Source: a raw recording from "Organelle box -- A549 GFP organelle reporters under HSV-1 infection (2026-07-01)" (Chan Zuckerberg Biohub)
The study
Live A549 human lung adenocarcinoma cells, each well carrying one GFP-tagged organelle marker, are left uninfected or infected with mCherry-tagged herpes simplex virus 1 (HSV-1) at MOI 3 and imaged on a spinning-disk confocal.

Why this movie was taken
It is one of 16 fields from infected well B2 with this marker; 9 uninfected fields (well A2) are the control. It was not chosen for what it shows, and fields of one well may overlap. Four panels show one field: top left, GFP-tagged H2BC21 (chromatin marker), a maximum projection that may not span the cells' whole depth; top right, label-free phase, one plane; bottom left, the virus's mCherry, which fills infected cells, one plane; bottom right, Hoechst (DNA), one plane. There are only 7 frames, at 0, 3, 6, 9, 12, 15 and 18 h after virus was added; cells can move, divide or detach unseen between them. Scale 0.351 µm per pixel. Fluorescence has fixed contrast with gamma 0.7, and the brightest parts can saturate. Bleaching, drift and focus are uncorrected.

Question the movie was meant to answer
Over 18 h after HSV-1 is added, do the chromatin marker, DNA stain, cell shape and viral mCherry signal change, and if so when and in which cells?

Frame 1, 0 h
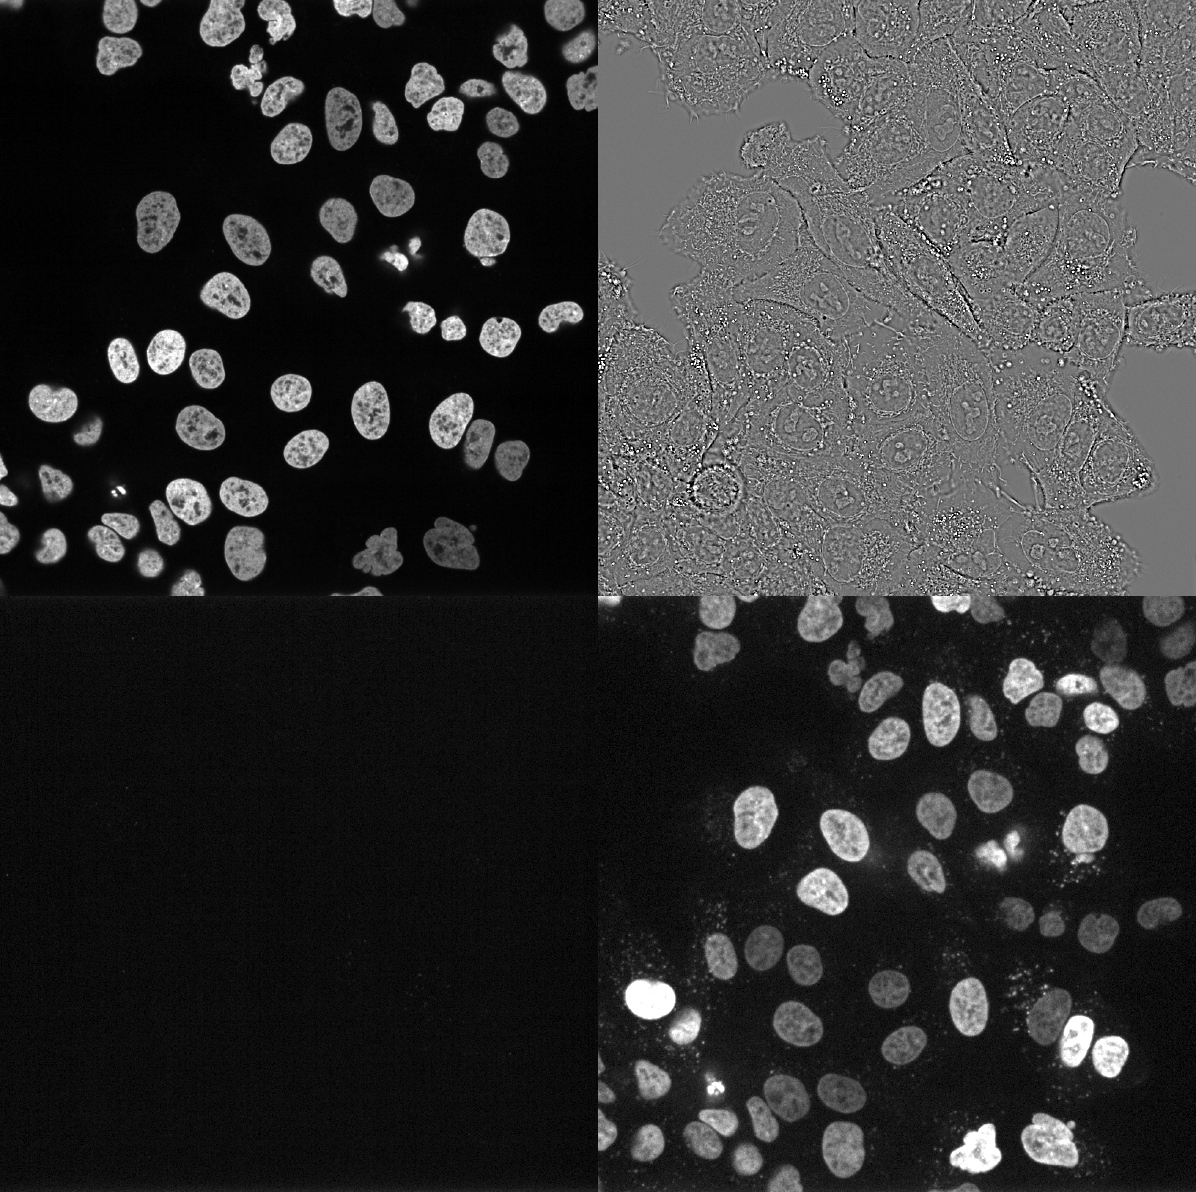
These are A549 lung epithelial cells growing as a patchy sheet, with flat, spread bodies and visible nuclei and nucleoli in phase. GFP-tagged H2BC21 is a core histone packed into nucleosomes, so it reports where chromatin lies, while Hoechst reports DNA itself. In HSV-1 infections generally, the capsid releases its genome into the nucleus, viral genes switch on in a cascade, and replication compartments grow and push host chromatin toward the nuclear rim. The mCherry should appear once a cell makes viral protein, and at MOI 3 roughly 95% of cells would be expected to receive an infectious particle.

At 0 h the cells look uninfected in every channel. Viral mCherry is essentially absent; its few faint specks partly coincide with cytoplasmic Hoechst puncta and uninfected wells show similar specks, so they are probably autofluorescent or dye-loaded vesicles rather than virus. Most nuclei are smooth ovals whose chromatin is finely textured throughout, with gaps matching nucleoli. The population is uneven beforehand: H2BC21 and Hoechst brightness vary independently, several nuclei are lobed, and there are a few compact, bright chromatin fragments. The fragments inside one rounded cell could be mitotic chromosomes as easily as a dying nucleus. Uninfected wells also contain lobed nuclei and rounded cells with condensed chromatin, so such features cannot later be credited to virus by themselves.

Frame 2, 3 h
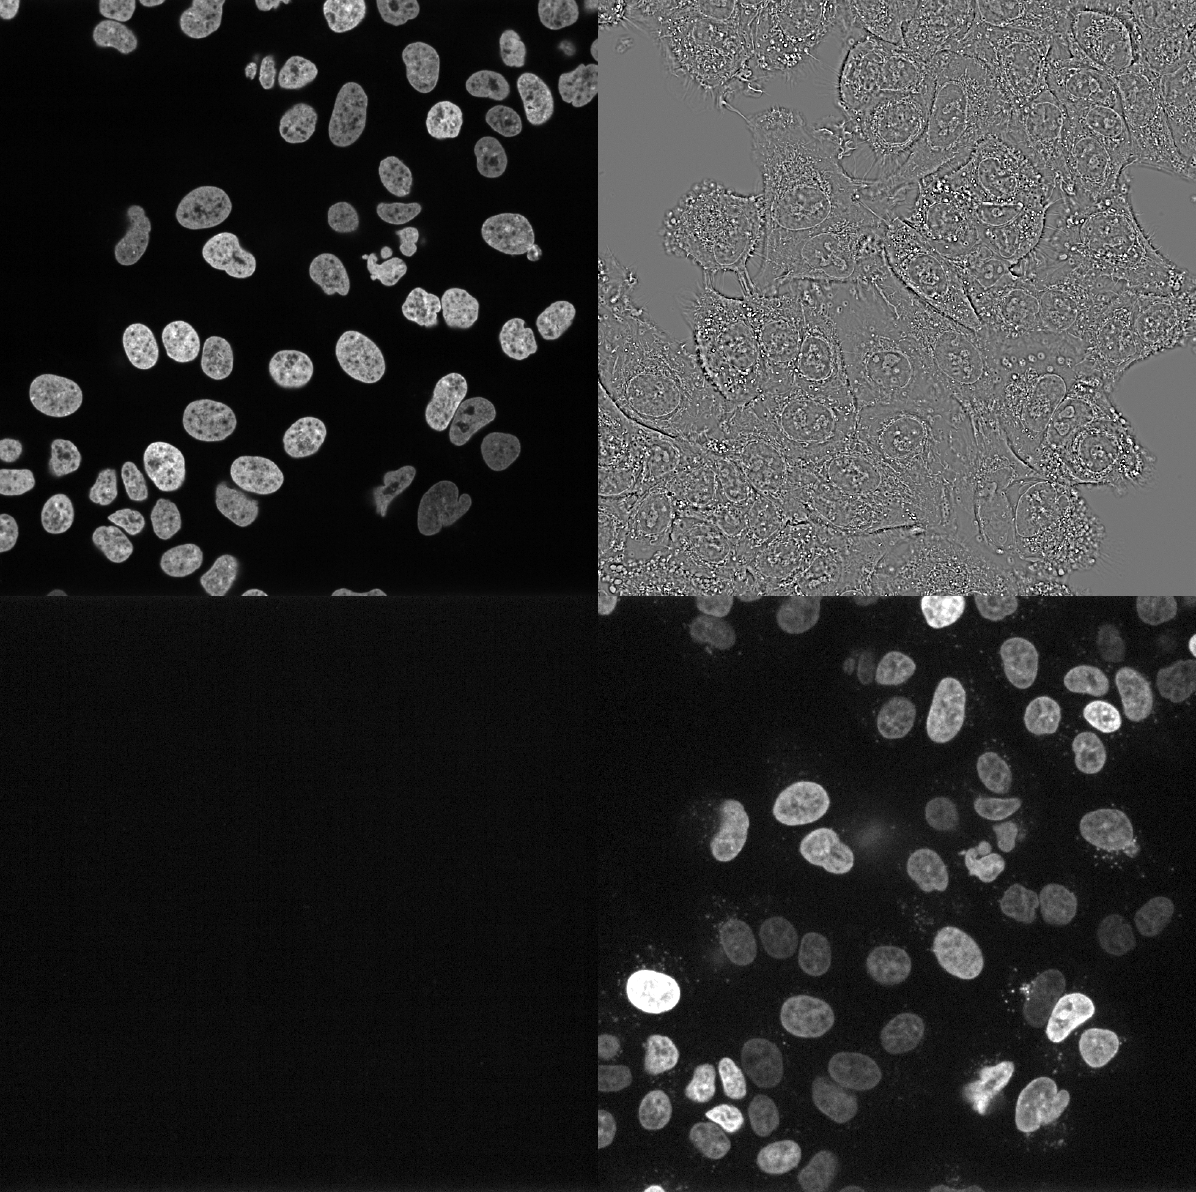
By 3 h the cells have not accumulated detectable viral mCherry, but chromatin in many nuclei has reorganised. Irregular, merged nucleolus-like gaps in H2BC21 have given way to smaller, rounder holes scattered through smoother-textured chromatin, with fainter matching changes in Hoechst; the largest gap in a typical nucleus falls from about 7.5 to 5.7 µm². The same shrinkage occurs in other fields of this infected well but not consistently in uninfected wells, which favours an early infection response over general stress, although focus differences make the comparison imperfect. In HSV-1 infections elsewhere, incoming genomes and early viral proteins alter nuclear bodies and host transcription before reporter protein builds up. The holes could be remodelled nucleoli or small, early viral compartments; no viral marker separates these, and uninfected nuclei also carry some small round holes.

The sheet stays attached, with cells moving and some nuclei bending or indenting. Two small, similar nuclei now lie where the rounded cell with chromatin fragments stood, so it probably completed mitosis. The central cluster is dimmer, textured, lobed chromatin with small satellite bodies, more like a micronucleated cell than a dying one.

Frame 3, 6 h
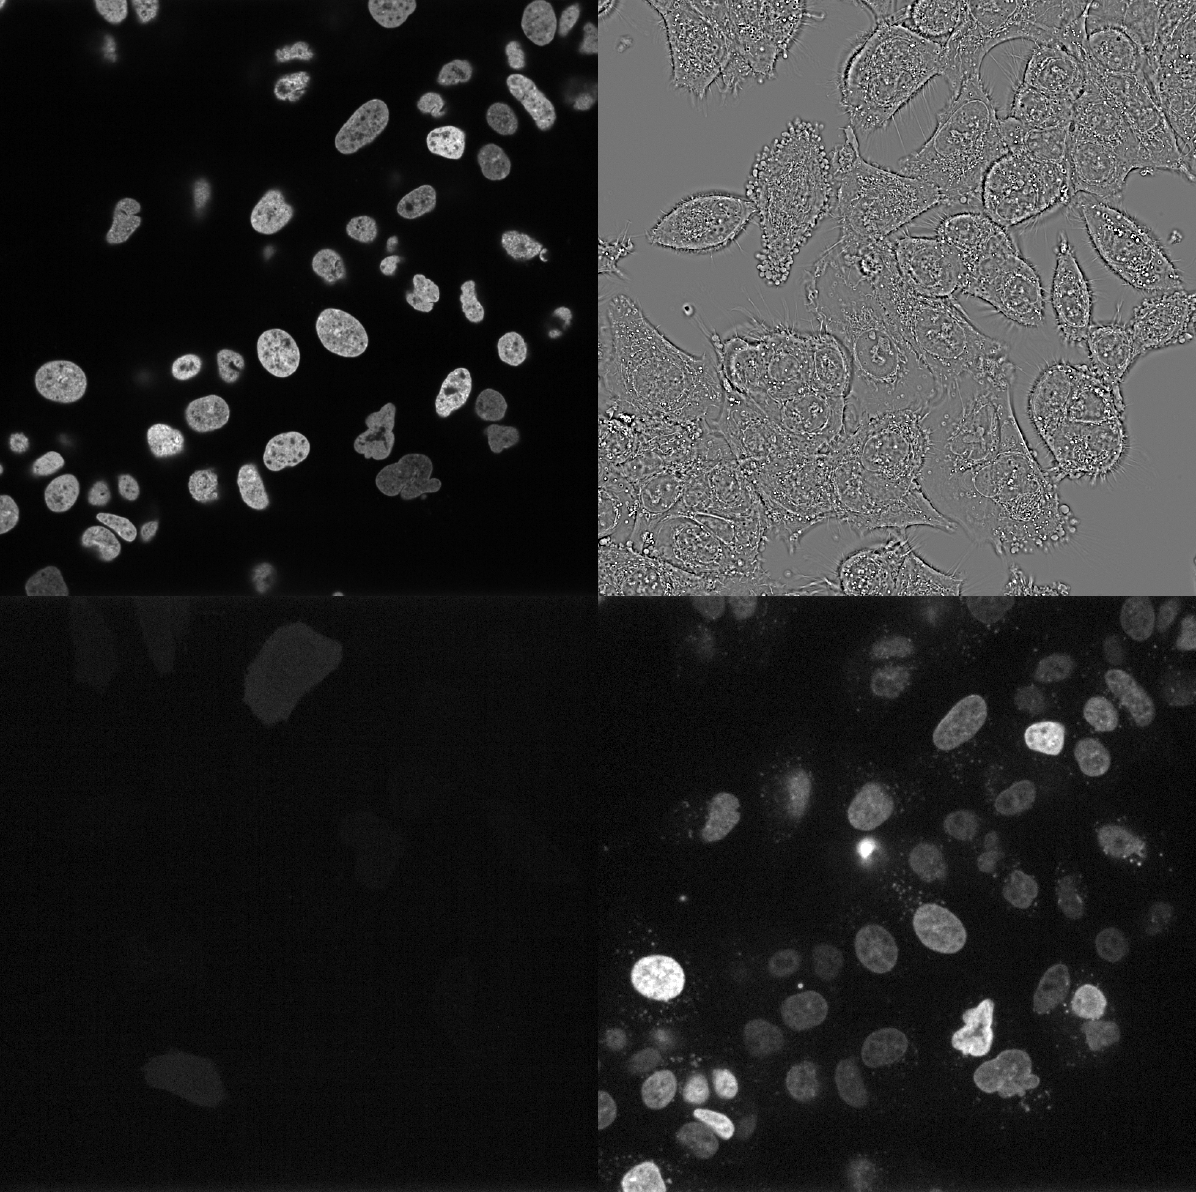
Infected cells have begun making viral protein by 6 h: mCherry now fills a few cells faintly and evenly, most clearly one large rounded cell near the top and one low in the sheet, with several others barely above background. The upper cell contains two irregular chromatin masses, one with a large gap in H2BC21, while the lower cell's nucleus is coarsely grainy. This fits viral remodelling, but other nuclei look similar without mCherry.

The broader change is retraction. The continuous sheet has opened into gaps, and many cells are thicker-edged or spindle-shaped with fine retraction fibres. Uninfected sheets stay flat and keep filling their gaps at this stage, so the retraction belongs to the infected well; since it reaches many mCherry-negative cells, it probably precedes detectable reporter in cells already carrying virus. HSV-1 commonly weakens adhesion and rearranges the cytoskeleton. The typical nuclear outline shrinks from about 180 to 140 µm² since 3 h, probably because rounding makes nuclei less flat, while uninfected nuclei stay near 200 µm². Nuclear Hoechst also drops by about half, faster than in uninfected cells, though one optical plane and rounding may contribute.

One compact, intensely Hoechst-stained body with little H2BC21 lies where a blurred Hoechst glow sat above the sheet at 3 h, so it is probably old dead material rather than a newly dying cell.

The small round holes seen at 3 h have not grown uniformly into large compartments, weakening the early viral-compartment reading.

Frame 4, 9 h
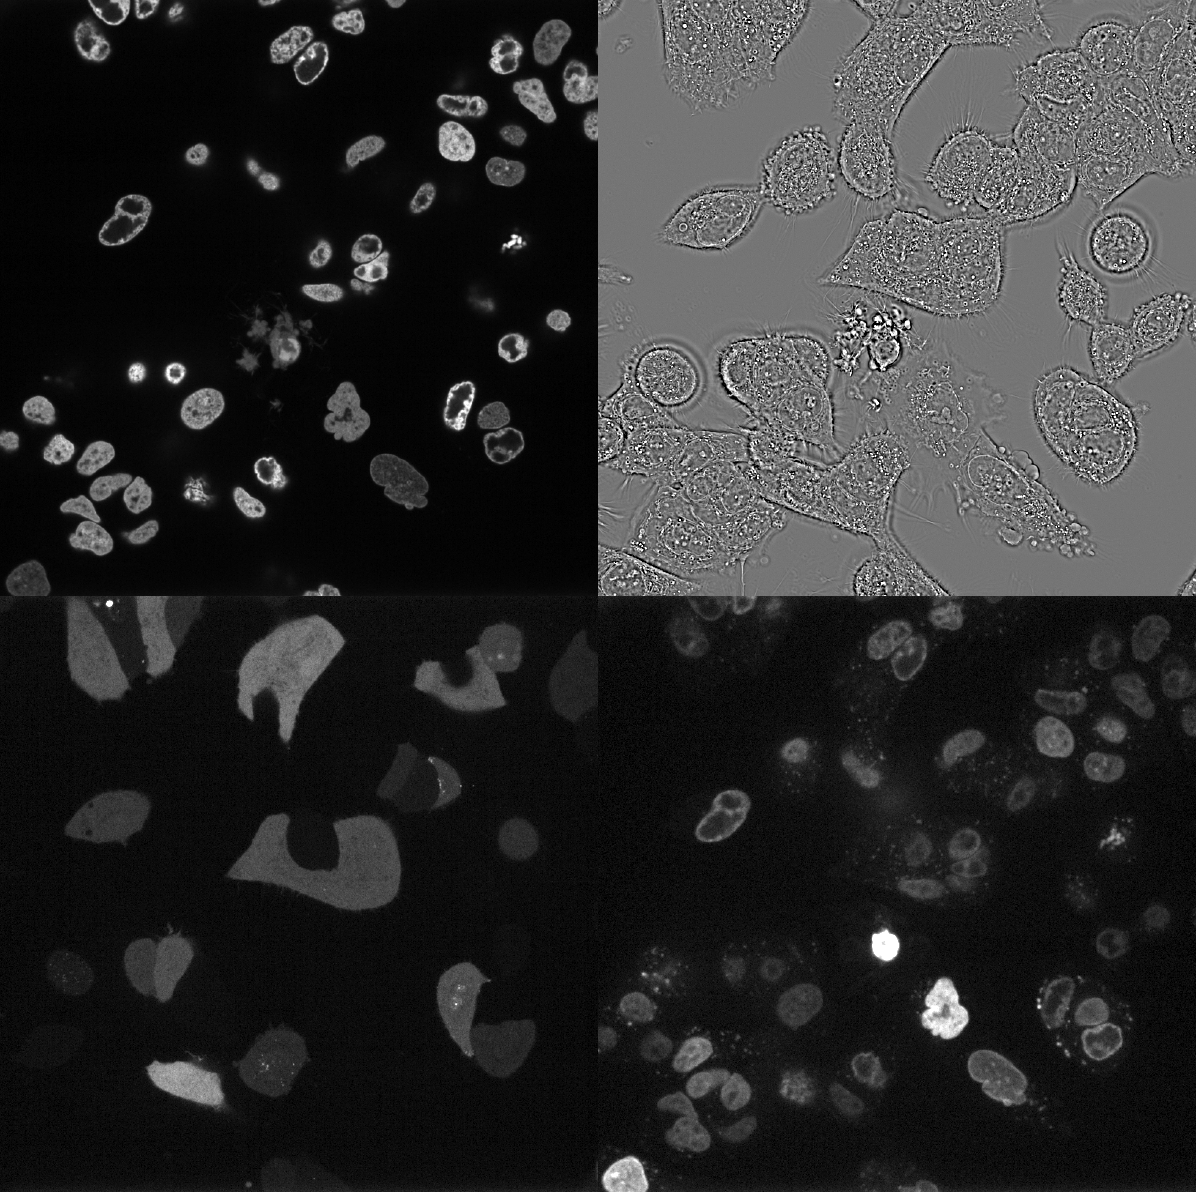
By 9 h viral gene expression has spread through much of the sheet, and chromatin has been pushed aside in most of the cells making viral protein. mCherry now fills well over a dozen cells at very different levels. In many of them H2BC21 forms a thin, clumped rim around one or a few large voids, and Hoechst shows matching rims. This fits HSV-1 replication compartments expanding and compressing host chromatin, which elsewhere displaces tagged H2B to the nuclear edge between about 6 and 11.5 h [PMC6832731], though nothing here labels viral DNA.

The link is cell by cell: strongly uneven chromatin marks 16 of 18 nuclei lying in clear mCherry but only 5 of 31 without it. Nuclei with little or no mCherry, including the lower-left cluster and the big lobed pair, keep textured chromatin, as does a small nucleus beside two hollowed ones. These cells may be infected later, or not at all. The rule is imperfect: the brightest mCherry cell has clumped, grainy chromatin instead.

One mCherry-negative cell has collapsed into blebs around compact Hoechst-bright DNA, so death need not follow strong reporter expression. A rounded, faintly mCherry-positive cell has condensed chromatin, either mitotic or dying. A second rounded cell, at left and faintly speckled with mCherry, stands where the most Hoechst-bright nucleus lay flat; its DNA is almost out of the imaged depth, and it may be entering mitosis.

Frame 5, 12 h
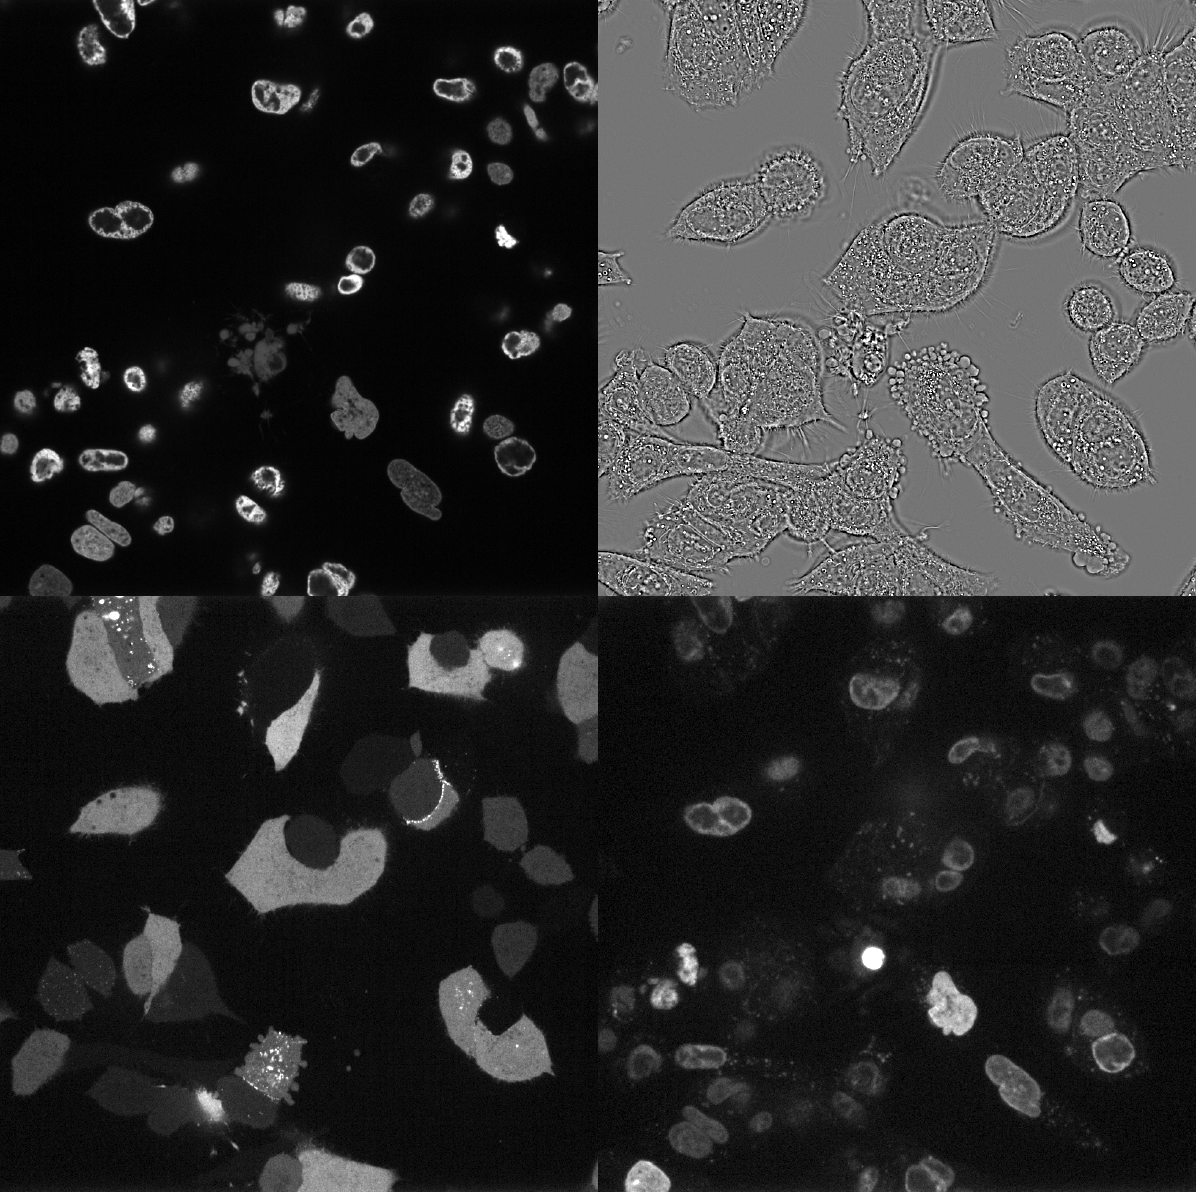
Infection moves into its late phase in cells already making viral protein, and starts showing in cells that lagged. Most cells mCherry-positive at 9 h are brighter, and new faint ones appear in the lower-left cluster and among the small cells on the right. Several nuclei in that cluster now have H2BC21 rims and voids where chromatin was evenly textured, consistent with later entry or slower gene expression. Near the top, a large hollowed nucleus seems to lie in a cell with barely any mCherry, so reporter level poorly predicts chromatin displacement. The small textured nucleus between two positive cells remains a holdout.

Infection has not blocked every division: the rounded, speckled cell at left is replaced by two adjoining cells with equal, faint mCherry and Hoechst-bright, irregular nuclei, so it probably divided. Meanwhile the brightest cell of 9 h shrinks in this plane to a blurred patch beneath its neighbours, by retraction or movement out of focus.

The mCherry beads that were sparse along one cell-cell contact at 9 h now line it, and a second contact is beaded too; this may be viral cargo directed to junctions, or vesicles. Blebbing affects a speckled mCherry-positive cell but also the mCherry-negative cell with the big lobed nucleus, so it is not specific to reporter expression.

The rounded cell with condensed chromatin at 9 h now probably holds one compact mass, favouring arrest or death over ordinary mitosis.

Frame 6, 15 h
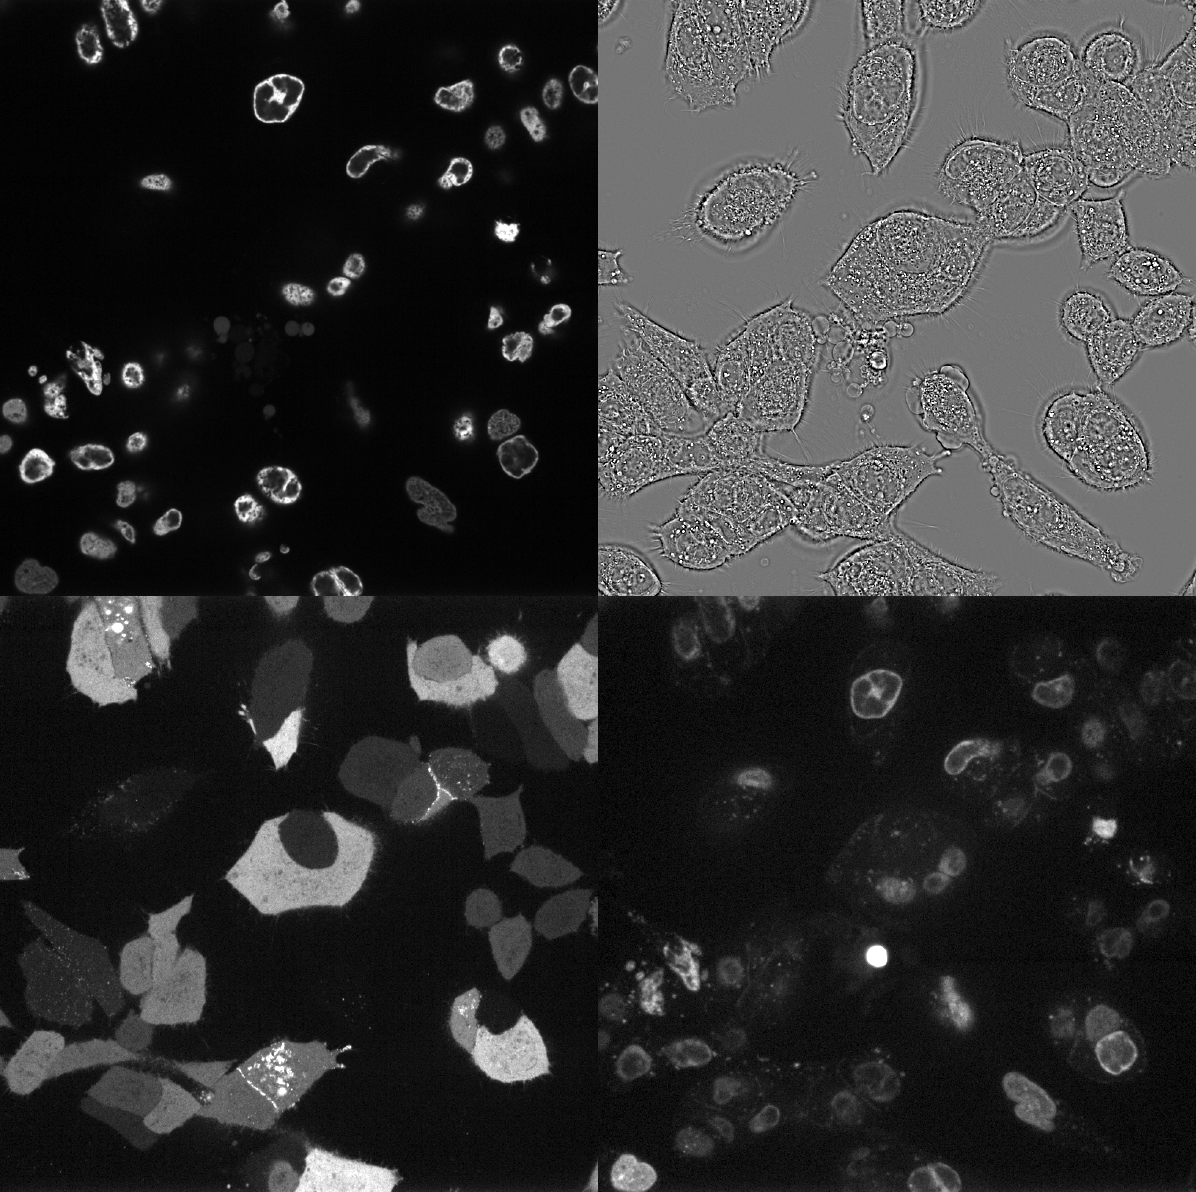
Infection keeps advancing through lagging cells, while one strongly infected cell is lost from view. Several faint mCherry cells brighten, including a round body seated in the bright cell at upper right, whose own nucleus is not visible. The large hollowed nucleus near the top now holds only a sharp H2BC21 and Hoechst rim with a central bridge, and its mCherry rises, so chromatin displacement probably preceded strong reporter expression there. The small nucleus between two positive cells still lacks a rim and void, but its chromatin is becoming coarser and its cell is now very faintly mCherry-positive, so it is lagging rather than untouched.

At left, the bright cell with paired hollow nuclei is gone, probably detached. Its rounded neighbour has spread into the space and carries faint, mostly peripheral mCherry specks, perhaps debris or virus from the lost cell. The two daughters of the dividing cell have flattened, but their chromatin is clumped and broken, with small satellite bodies, so that mitosis probably segregated chromosomes badly.

Mottled blebbing is not necessarily terminal: the speckled cell has respread with larger mCherry puncta, whereas the mCherry-negative cell with the lobed nucleus has shrunk and its H2BC21 has faded, suggesting death, though lifting out of focus could contribute. mCherry now outlines a three-way junction, favouring contact-directed cargo over random vesicles.

